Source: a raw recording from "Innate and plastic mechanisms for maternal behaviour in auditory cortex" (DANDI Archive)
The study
The authors image calcium in excitatory or inhibitory neurons of the auditory cortex of female mice while playing pure tones, recorded pup distress calls, or calls morphed to be faster or slower. They compare pup-naive virgins with females experienced with pups, to ask how much of the cortex's sensitivity to pup calls is innate and how experience and oxytocin shape it.

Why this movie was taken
It is one of many recordings in the collection, not chosen for what it shows. Mouse EV42 (C57BL/6) is a virgin female co-housed with a mother and litter; left auditory cortex, in vivo. Excitatory neurons carry a calcium indicator (exact indicator not recorded); a cell brightens as calcium rises with firing. Calls with changed inter-syllable interval were played; the session label includes j1a, listed as a non-prototype call. Sound times are not stored, so no change can be tied to a particular sound. One grey two-photon panel, about 3.9 frames per s, 59.14 s excerpted from a longer recording (raw frames 905-1138 of 2020). Three-frame running mean (0.8 s), light smoothing, fixed contrast; no motion or bleaching correction. Scale not recorded; the picture may be rotated or mirrored.

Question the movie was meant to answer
Do excitatory neurons change their calcium signal while tempo-morphed pup calls are played, and if so which cells and when?

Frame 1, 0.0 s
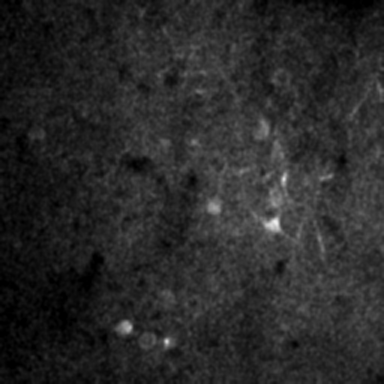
Excitatory neurons of the left auditory cortex, mostly pyramidal cells, receive thalamic and local cortical input on their dendrites, while neighbouring inhibitory cells limit when they fire. Each spike opens voltage-gated calcium channels; calcium binds the indicator, which brightens quickly and fades over roughly a second as the cell clears the ion, so at about 4 frames per second we see bursts rather than single spikes. The experiment probes whether these cells, in a virgin living with a mother and litter, respond to pup calls whose syllable rhythm has been altered.

At this moment the population looks mostly quiet. Only a scatter of somata stands out from a dim haze of neuropil, the mesh of fine axons and dendrites, and the dark gaps are probably blood vessels. One pale ring near the lower edge is a soma whose nucleus excludes the indicator, as in healthy cells. The brightest cell, angular with processes leaving its corners, and two compact bright bodies flanking the ring could be firing, but strong expression or indicator leaking into the nucleus would look the same; filled somata are often less responsive in other preparations. One frame gives brightness, not change, so activity must be judged from what rises and decays next.

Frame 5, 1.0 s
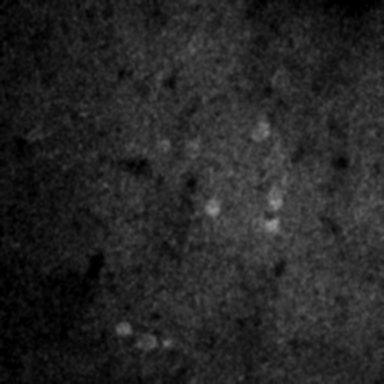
The angular neuron and the bright cell left of the lower ring are probably clearing calcium after bursts that ended as the clip began. Within 1.0 s each loses about half its brightness above the surrounding neuropil. The angular neuron also loses the processes at its corners, and thin neurites along the right margin and the compact body on the other side of the ring fade over the same interval. Pumps and exchangers empty thin processes quickly because these have much surface for little volume. Fading of several separate structures together suggests that they had been active in the same bout, perhaps through a shared input.

A change in depth, as breathing or body movement can cause in a living brain, could also dim many things at once, and fine processes are the most sensitive to it. It is the weaker reading here, because the dark probable vessels stay cut as before, the ring does not fade, and the round soma loses only about a fifth of its brightness. The earlier ranking of cells by brightness therefore probably reflected recent firing as well as expression.

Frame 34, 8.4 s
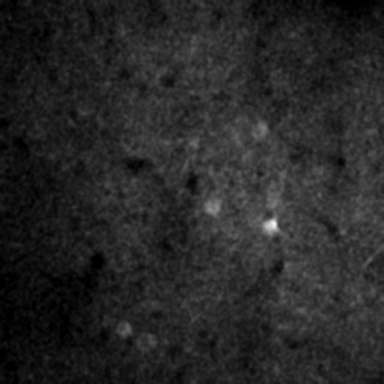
Two excitatory neurons fire in turn, the first plausible calcium responses here. A soma above and left of the angular neuron, beside a vessel, rises from near the neuropil at 4.4 s to a clear peak at 5.1 s and is fading by 5.9 s. A thin process below it and several compact bright bodies around it light up within the same second, probably dendrites or axons cut across, active with it. The dark vessels and the ring near the lower edge stay cut as they were, so calcium entry explains this better than a new slice, although micron-scale shifts can still affect such fine structures.

The angular neuron shows a small rise near 3.1 s, falls almost to the neuropil by 4.4 s, then climbs steeply from 6.1 s to a peak near 6.9 s, its processes filling with it. It dims unevenly to 8.4 s, still well above its earlier level. Spikes opening calcium channels in soma and dendrites, followed by slower clearance, would give this pattern. Most other somata stay nearly flat, so few cells are active at once, and no call can be assigned to either response.

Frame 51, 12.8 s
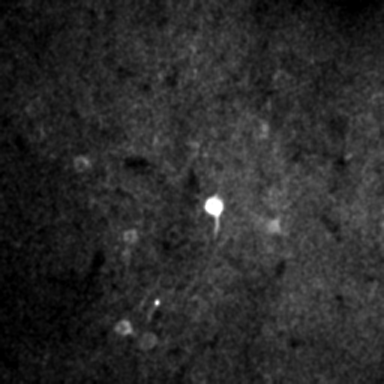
The round neuron beside the angular one now fires a strong burst, the clearest calcium response so far. Its soma stays dim and similar in size from 8.4 to 12.0 s, then becomes bright enough by 12.8 s to saturate the display, as does little else in the field. A process leaving its base, only a faint thread at 12.0 s, lights up with it, probably a proximal dendrite filled with calcium by spikes spreading back from the soma. A depth shift is unlikely, because the soma had held steady until then and its nearby vessel is cut much as before.

The angular neuron stays bright until 9.2 s and drops by 10.0 s, consistent with calcium clearance. Fine neurites appear beneath it then; they may be active, or a slight tissue shift may have exposed them. A ringed soma to the left, with compact bodies beside a vessel above it, lights up near 12.0 s and fades by 12.8 s, probably a smaller transient. By 12.8 s the cell left of the lower ring and the angular neuron are also brightening. Each burst is confined to a few cells, but several now begin within a second of one another.

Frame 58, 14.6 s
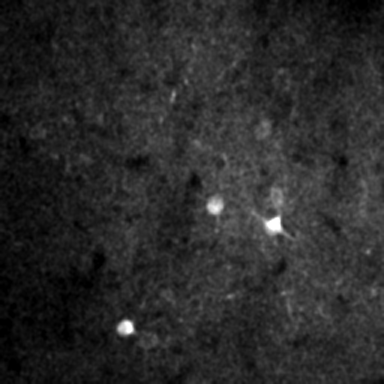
Two more neurons join the round cell's bout: the cell left of the lower ring and the angular neuron both go through strong calcium rises while the round neuron begins to clear its own. The lower cell turns from a ring at 12.8 s into a saturated soma by 13.3 s, with short neurites and a bright point beside it that fade within about a second and probably belong to its dendrite. The angular neuron brightens more than fourfold between 12.5 and 14.6 s, and its corner processes refill. That two-second climb suggests continued spiking that adds calcium faster than the cell removes it.

The round soma stays saturated until about 13.3 s, then dims steadily as its process fades to a thread, as expected once firing slows and pumps and exchangers remove the ion. A ringed soma farther left flashes near 13.3 s and is nearly dark again by 14.3 s. The probable vessels and the lower ring are cut much as before, so these are better read as calcium transients than as refocusing. Their close but staggered onsets are compatible with a shared input or with one cell driving another; the order alone decides neither.

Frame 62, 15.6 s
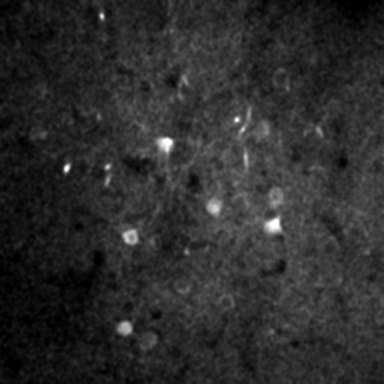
A bout of shared activity begins, and two more excitatory neurons brighten together in it. The ringed soma on the left and the soma up and left of the round neuron, which had its own transient near 5.1 s, are barely visible at 15.1 s, faint at 15.4 s and bright by 15.6 s, the upper one with a thin process below it, probably a dendrite. Compact bright bodies and short neurites light up across the field from 14.8 s and strongly by 15.6 s. They are probably dendrites or axons of active cells, since vessels and the lower ring stay cut as before. A shared input would raise calcium in somata and fine processes at once. A small depth shift could brighten fine processes too, but would not make two somata bright while leaving their neighbours unchanged.

The angular neuron peaks near 15.1 s and begins to dim, its processes emptying first. The round neuron and the cell left of the lower ring keep dimming smoothly, which continues their earlier decay and fits calcium clearance after their bursts.

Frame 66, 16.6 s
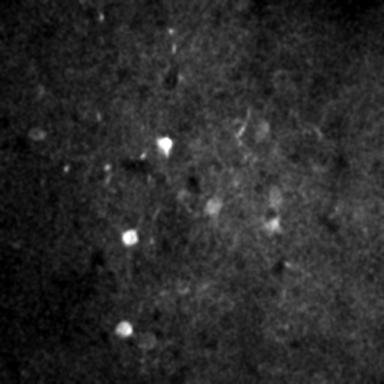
The two neurons that brightened together reach the peak of their bursts, at the height of a shared bout. The left soma goes from a clear ring at 15.6 s to a saturated body by 16.1 s, and the upper soma saturates by 15.9 s. Thin processes near both strengthen with them and fade by 16.6 s while the somata stay bright. These are probably dendrites clearing calcium faster than the cell bodies, as expected from their larger surface for their volume. The neuropil haze rises by roughly a tenth at 15.9 s, compact bodies and neurites glow across the field, and faint ring-shaped somata appear in its lower centre, so many axons, dendrites and some further cells are active together. A common input is therefore likely, though its source is unknown.

Vessels and the lower ring stay cut as before, so the flickering bodies are better explained by activity in thin processes than by refocusing. The angular neuron's steady dimming is then mostly calcium clearance. The cell left of the lower ring stops decaying and brightens again from about 16.1 s, probably a second burst joining the bout. The round neuron continues its slow decline.

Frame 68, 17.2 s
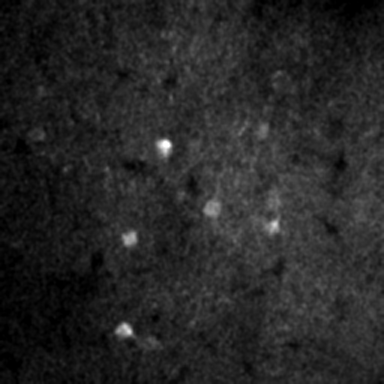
The left neuron is probably now clearing calcium from its burst, while its partner above stays high, so two cells that rose nearly together are falling at different rates. The left soma drops from saturated at 16.6 s to moderate by 17.2 s; the upper one keeps a saturated core but loses brightness in its lower, tapering part. The upper cell may have fired more or longer, though saturation can hide the start of its decay.

Compact bodies and neurites fade across the field in the same half second and the neuropil haze falls back, so the shared bout is ending and thin processes are emptying before the somata. The round and angular neurons change little, and the vessels stay cut as before, which argues against a new slice as the cause.

The cell left of the lower ring loses about a fifth of its brightness, as expected if its second burst is already over.

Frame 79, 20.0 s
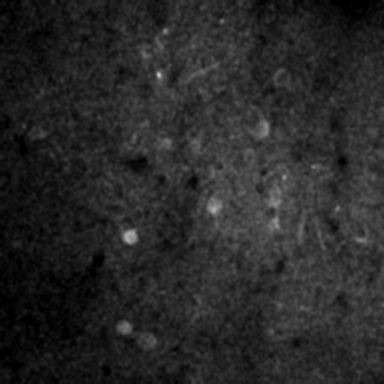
The upper neuron now clears the calcium from its burst, while its left partner, which rose with it, probably fires again. The upper soma stays saturated until about 17.7 s, then fades steadily to a faint body by 19.5 s. Its neighbouring vessel stays dark and the round neuron barely changes, so pumps and exchangers removing calcium explain this better than movement.

The left soma declines to 18.4 s, turns up by 18.9 s, peaks near 19.5 s and eases by 20.0 s. A faint ringed soma near the top and a small cell at lower right brighten weakly at about the same time, just after compact bright bodies at the top of the field flash near 18.4 s. The left cell's second rise is therefore not shared with its former partner, but others may take part, so membership of these bouts changes from one to the next.

The cell left of the lower ring and the angular neuron decay smoothly while the ring persists, favouring real clearance. By 20.0 s both are dim.

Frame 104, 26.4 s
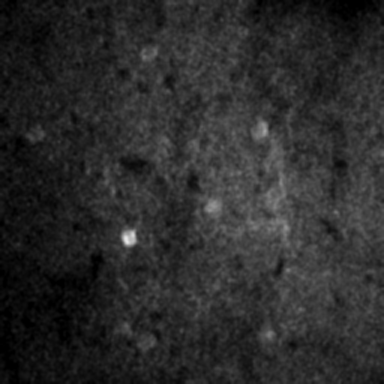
The left neuron clears the calcium from its second rise, rests, then fires another burst. Its soma is still bright at 21.0 s, drops by 22.0 s and settles as a dim, ring-like body through 25.3 s, before turning bright at 26.4 s, apparently still climbing. The round neuron and lower ring change little, so firing explains this better than movement. This repeated activity in one cell, while its former partner above stays faint, supports at least partly separate control of the two, perhaps through different inputs or local inhibition.

The cell left of the lower ring sinks to a faint outline by about 24 s with no new rise, completing its recovery. The field is otherwise quiet, apart from a brief flash of compact bodies and a streak near the top at 20.5 s and a small rise in the lower-right cell near 23.8 s.

By 26.4 s other structures brighten with the left neuron: a ringed soma near the top, the lower-right cell, and diffuse streaks around the angular neuron, whose own soma is dim. The streaks are probably dendrites or axons of other cells carrying calcium, so a new shared bout seems to be starting.

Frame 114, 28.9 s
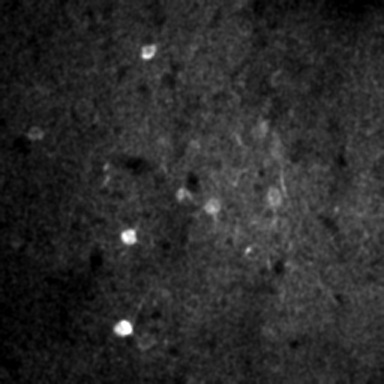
A second shared bout is under way, and the cell left of the lower ring joins it with a sustained burst. Its soma is a faint outline at 26.4 s, bright by 26.9 s, levels off until about 28 s and then climbs again to saturation by 28.9 s, so two volleys of spikes probably follow each other before the cell can clear its calcium. The adjacent ring stays dim, so movement is unlikely.

Other cells follow the same two steps. The left neuron peaks around 27.1 s, dips at 28.2 s and rises again by 28.7 s. The topmost ringed soma peaks near 26.9 s, falls at 27.6 s and rises strongly by 28.9 s, and a soma between a vessel and the round neuron emerges only in the second step. Rises in separate cells within a few tenths of a second suggest a shared input. Compact bodies and streaks glow in the first step as well, probably active fine processes.

The soma just above the angular neuron roughly doubles and shows a dark nucleus inside a clear ring, as in healthy cells; the angular soma itself remains dim. The lower-right cell brightens and fades with the first step, probably a small calcium event.

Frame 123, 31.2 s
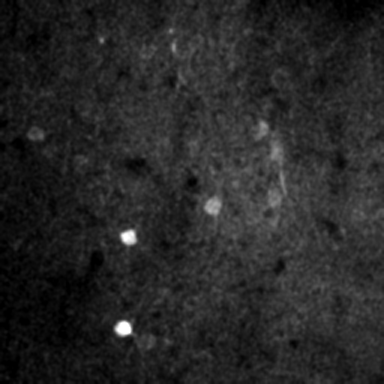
The lower-left pair of excitatory neurons keeps calcium high, probably by continued or repeated firing. The left neuron dims to a moderate level by 29.7 s, then climbs back to near saturation by 31.2 s, as expected if spiking pauses, calcium is pumped out and a new burst follows. The cell left of the lower ring stays at or near saturation, so its burst has lasted over two seconds more, although saturation hides smaller changes. The round neuron also rises slightly, peaking near 31.0 s, perhaps a weak response alongside the left cell's.

The topmost soma loses most of its brightness by 29.7 s and is nearly gone by 31.2 s, and the soma beside the vessel disappears too. Both fell after rising with other cells, so calcium clearance is the simplest account.

Near the angular neuron, a long process and a side branch brighten together from 29.7 s, peak around 30.0 to 30.5 s and fade. They may be dendrites of one cell sharing a calcium event. The angular soma does not rise with them, so their parent cell probably lies outside the plane of view. The vessels stay cut as before.

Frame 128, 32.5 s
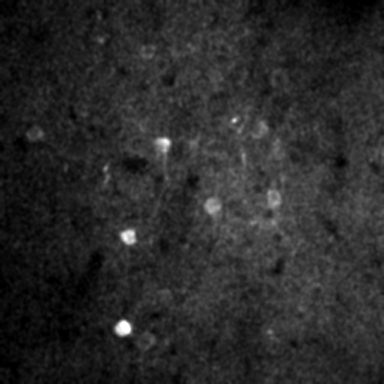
The upper neuron starts a new burst, just as its former partner, the left neuron, rises again. The upper soma is barely visible through 32.0 s, faint at 32.3 s and bright by 32.5 s, with a thin process below it that is probably a dendrite filling with calcium. The left neuron clears calcium until about 32.0 s, then turns up and is clearly brighter by 32.5 s. This second near-joint onset makes an occasional shared input more plausible, so the separate control I argued for at 26.4 s is at most partial.

A bright body and short neurites to the right of the upper cell emerge with it, in the same places where they lit during its transient near 5.1 s and its burst near 15.9 s. They are probably its own dendrites or those of cells that fire with it. The round neuron, the vessels and the lower ring barely change, so refocusing is not needed to explain the pair. The long process near the angular neuron fades as its own calcium event ends.

The cell left of the lower ring stays saturated, its calcium still held high, probably by continued firing.

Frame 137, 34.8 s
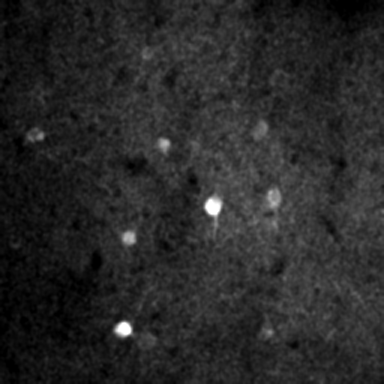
The round neuron fires its second clear burst while the upper and left neurons reach the peak of theirs and then begin to clear. Its soma begins to brighten near 33.0 s, about half a second after the pair, climbs to saturation around 34.1 s and stays there at 34.8 s. The process at its base strengthens with it, as in the 12.8 s burst, probably as calcium enters the proximal dendrite. The soma just above the angular neuron rises modestly, while the vessels stay cut as before, so firing is the likely cause.

The upper soma peaks at about 33.0 to 33.3 s and the left one holds until about 33.5 s, then both dim. The upper cell's long process and the bright bodies near it fade first, as thin processes should. The topmost ring, the lower-right cell and the far-left ring rise and fall over the same two seconds, so the joint burst extends beyond the pair, which supports a shared input. The round neuron now follows the pair, whereas its first burst preceded theirs, arguing against a fixed firing order.

The cell left of the lower ring stays saturated.

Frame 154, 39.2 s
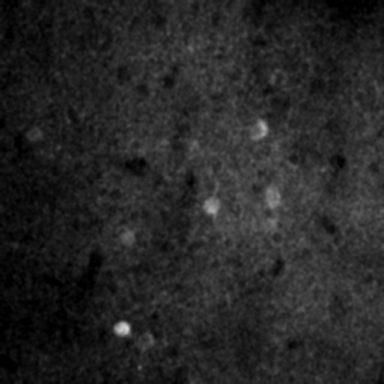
The active cells are mostly returning toward rest, and the long burst in the cell left of the lower ring is easing. That soma holds near saturation until about 38.4 s, then dims clearly by 39.2 s, while the ring beside it persists. Calcium entry has probably dropped below removal after roughly ten seconds of high calcium, though saturation may have hidden an earlier slowdown.

The round neuron fades fast at first and then slowly, its basal process thinning early, as expected when calcium clears after a burst. The left neuron dips at 35.3 s, rises again to 36.4 s and then decays steadily, probably one more short burst. The upper neuron keeps fading through that rise, then makes a small one of its own near 37.8 s, when the compact bodies beside the left vessel also brighten. It is probably a weak burst, since the vessels and neighbouring somata do not change. The pair's coupling is therefore only occasional.

At 39.2 s the higher of the two somata above the angular neuron brightens as a crescent around its nucleus. This may be a small calcium event, but its decay has not yet been seen.

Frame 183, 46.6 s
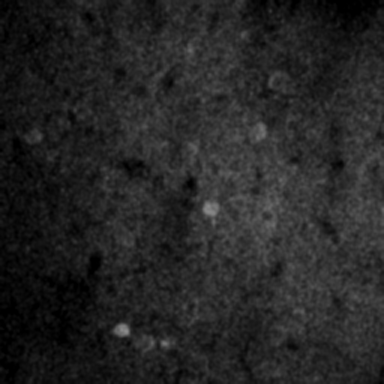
The cell left of the lower ring fires again before its calcium can recover, so my reading that its long burst was easing was premature. Its soma returns from moderate at 39.2 s to saturation at 40.5 and 41.7 s, while the adjacent ring barely changes. A thin process toward the round neuron appears during this rise and is gone by 43.0 s; it may be this cell's dendrite. The soma then falls clearly to 44.0 s and more slowly afterward, as expected when calcium entry drops below removal.

The angular neuron makes a brief small rise near 40.7 s and is back at rest by 42.2 s, so it is still in view but mostly silent. The soma just above it, raised since about 27 s, sinks slowly after 41.5 s. The left neuron fades into the neuropil by 43 s and the round neuron dims slowly. A triangular cell below the ring brightens for about a second near 42.8 s, perhaps a small calcium event.

Around 44 s almost nothing is active, the quietest moment so far. A compact bright body beside the lower ring and faint neurites flash at 45.3 s, probably active fine processes, and activity is low again by 46.6 s.

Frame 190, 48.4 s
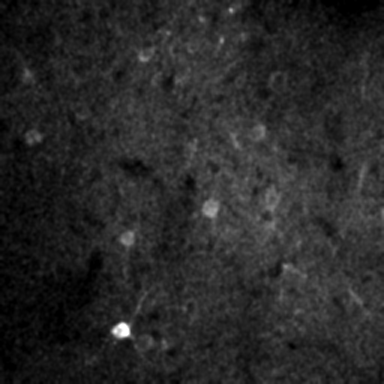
The cell left of the lower ring fires a new burst, after several seconds of lower calcium. Its soma stays moderate through 47.9 s, then climbs steeply to saturation by 48.4 s while the adjacent ring barely changes, so calcium entry explains this better than movement. A thin process pointing toward the round neuron brightens with it from 48.1 s and now clearly reaches the soma. It lies where one appeared in the earlier burst, which strengthens my guess that it is this cell's dendrite, probably filled by back-propagating spikes.

The left neuron emerges first, by 47.6 s, is brightest near 48.1 s and eases by 48.4 s, perhaps a smaller burst. It also led this cell by about half a second near 26.4 s. A shared input or a connection is possible, but two cases and the frame averaging prove neither.

Other structures flash in the same second: neurites at the right margin and the compact body beside the lower ring near 47.4 s, then bright bodies and the topmost soma near 48.1 s. With the vessels unchanged, these are probably small calcium events in fine processes and one more cell. The round neuron stays nearly steady.

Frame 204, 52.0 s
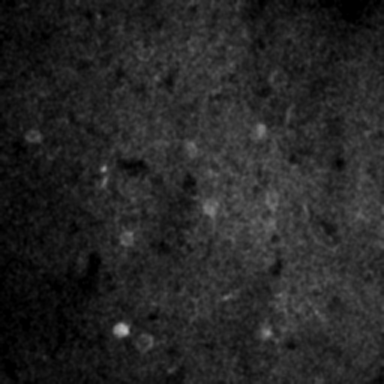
The cell left of the lower ring has ended its burst and is clearing calcium. Its soma stays saturated to about 50 s, then dims to a moderately bright body by 52.0 s while the ring beside it persists, which favours real decay over movement. The thin process joined to it is strongest near 48.9 s and almost gone by 49.7 s, before the soma visibly falls. A dendrite should clear calcium faster than the cell body, and saturation also hides the start of the soma's decline. Neurites at the right margin fade at the same time, as their own activity ends.

The left neuron dims to near the neuropil by 49.9 s, with a thread below it sharp at 48.9 s, and recovers weakly by 50.7 s together with the topmost ring. These are small changes, but they fit minor bursts followed by clearance, and the vessels stay cut as before.

At lower right, a compact cell emerges by 50.7 s, peaks near 51.5 s with short processes and falls by half within about a second. That rise and decay in soma and processes together is probably a real calcium event. The round neuron dims only slightly.

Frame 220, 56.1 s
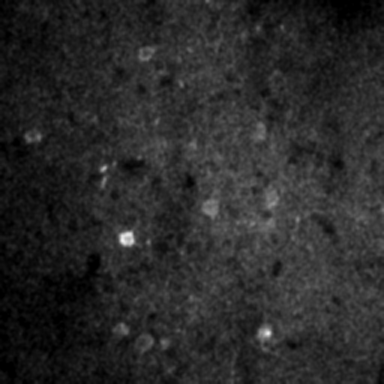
The left neuron fires a strong new burst at the end of this interval, and other cells rise with it while the cell left of the lower ring finishes recovering. The left soma is nearly lost at 55.3 s and bright enough to saturate by 56.1 s, with its nucleus still darker than the surrounding cytoplasm. The compact bodies beside the left vessel light up again in the same half second, and the vessels themselves are unchanged, so calcium entry explains the rise better than refocusing. A smaller rise of the left soma near 53.5 s, together with bright bodies near the top, was probably a weaker burst.

The lower-right cell climbs from about 54.5 s and is at its brightest yet by 56.1 s, with short processes, and the topmost ring returns from 55.8 s. Both had brightened with the left neuron near 27 and 33 s, so a shared input to these cells is increasingly plausible, although the lower-right cell starts earlier this time.

The cell left of the lower ring dims smoothly while the ring persists, as expected of calcium clearance, and does not join. The round neuron stays nearly steady.

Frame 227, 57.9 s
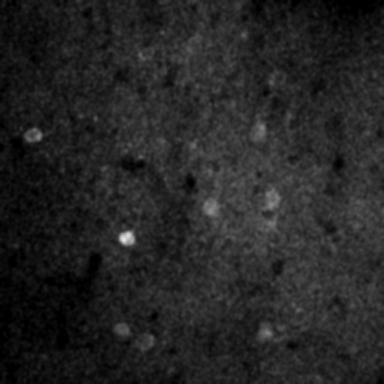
The left neuron reaches the peak of its strong burst, as part of another shared bout, then starts clearing its calcium. Its soma saturates from 56.3 to about 57.3 s. A short process at the soma's upper corner strengthens with it and then thins, probably a proximal dendrite filled by back-propagating spikes. By 57.9 s uneven structure shows inside the soma again, as expected when removal overtakes entry.

Three other cells follow a similar course. The lower-right cell stays at its brightest until about 57 s and falls to about half by 57.9 s; the topmost ring peaks near 56.6 s and fades; the far-left ring rises to a peak near 57.2 s, somewhat later. The compact bodies beside the left vessel peak near 56.6 s and empty first, as thin processes should, and the neuropil haze rises slightly. Because the vessels stay cut as before, this looks like calcium entering several cells together rather than a new slice.

The round neuron and the cell left of the lower ring stay nearly steady, so the bout recruits only some of the cells that fired earlier.

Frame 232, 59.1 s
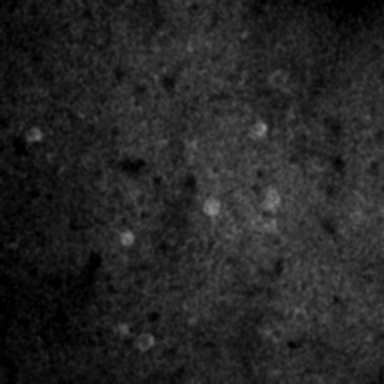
The left neuron keeps clearing the calcium from its strong burst, and no other cell shows a convincing new one. Its soma dims steadily from near saturation at 57.9 s to moderate by 59.1 s, while the round neuron nearby stays much the same. The lower-right cell and the far-left ring decay alongside it and the topmost ring is already dark, as expected when a shared bout ends and each cell pumps its calcium out. The soma just above the angular neuron brightens slightly only at the end, too late to see whether it decays.

Over the recording, activity stays sparse, with few somata bright at once, but it is partly coordinated: bursts gather into bouts near 13, 16, 27 to 29, 33 and 56 s, with quiet gaps between. The left, upper, round and angular neurons and the cell left of the lower ring give the most convincing responses, and the topmost and lower-right cells join several bouts. Fine processes flicker with them while vessels and unresponsive cells stay unchanged. Without sound times, none of this can be tied to an altered call rather than spontaneous firing.

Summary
Excitatory neurons convert thalamic and cortical input into spikes, while local inhibition, not labelled here, normally limits them. Spikes admit calcium quickly; pumps and exchangers clear it over seconds. Few somata were bright at once, but their bursts gathered into shared bouts near 13, 16, 27 to 29, 33 and 56 s, with quiet gaps such as 44 s. The round neuron fired strongly near 12.8 and 34.1 s, its basal process brightening with its soma. The angular neuron fired near 6.9 s and again from 12.8 s, peaking at 15.1 s, then stayed mostly silent apart from a small rise at 40.7 s. The upper neuron rose at 5.1, 16 and 33 s, the last two times with the left neuron, which also rose near 19.5, 27, 31, 36.4 and 56.3 s. The cell left of the lower ring rose at 13.3 s, held calcium high from about 28.5 to 38.4 s, peaked again by 41.7 s and after 48.4 s, and was faint by 59.1 s.

Compact bodies and neurites flashed with these bursts, often in the same places. Vessels and unresponsive cells kept nearly the same appearance throughout, so these flashes are mostly activity in dendrites and axons; micron-scale depth shifts, to which such small structures are sensitive (PMC7318612), may add a little.

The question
Partly. Excitatory neurons clearly change their calcium signal. Five give convincing responses: the round neuron (12.8 and 34.1 s), the angular neuron (6.9 and 15.1 s), the left neuron (16.1, 27, 33 and 56.3 s), the upper neuron (5.1, 16 and 33 s) and the cell left of the lower ring (13.3, 28.5 to 38.4 and 48.4 s). The topmost and lower-right cells show smaller rises, mostly shared with the left neuron.

The movie cannot show that altered calls caused any of this. Sound times are missing and silence is not identified, so spontaneous firing fits equally well. In another recording of the same field in this mouse, with prototypical calls, the same main neurons also brightened strongly, so their activity is not specific to altered tempo. Sparse activity is also typical of auditory cortex: in awake rats, sounds drove under 5% of neurons strongly at any instant (PMC2214813).

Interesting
1. Cells fired together more than chance: ten responsive or partly responsive somata had a mean pairwise correlation of 0.24, against about 0.06 at the 95th percentile when their traces were shifted in time. A shared sensory input, or a network event linked to arousal or movement, could do this. I am fairly confident of the coordination, not of its source. Sound times with pupil and movement tracking would separate these.

2. The left and upper neurons twice rose nearly together, and the left neuron at other times rose with the topmost and lower-right cells instead. They may share inputs that local inhibition or other inputs can override. Confidence is moderate, with few events. Longer recordings and sound alignment would test whether different calls recruit different groups.

3. The cell left of the lower ring held calcium high for roughly ten seconds. This could mean persistent firing, repeated bursts or slow clearance. Its two-step rise and its much faster fall after 41.7 s make repeated firing likelier than slow clearance alone, but saturation hides detail. Faster unsaturated imaging with cell-attached recording would settle it.

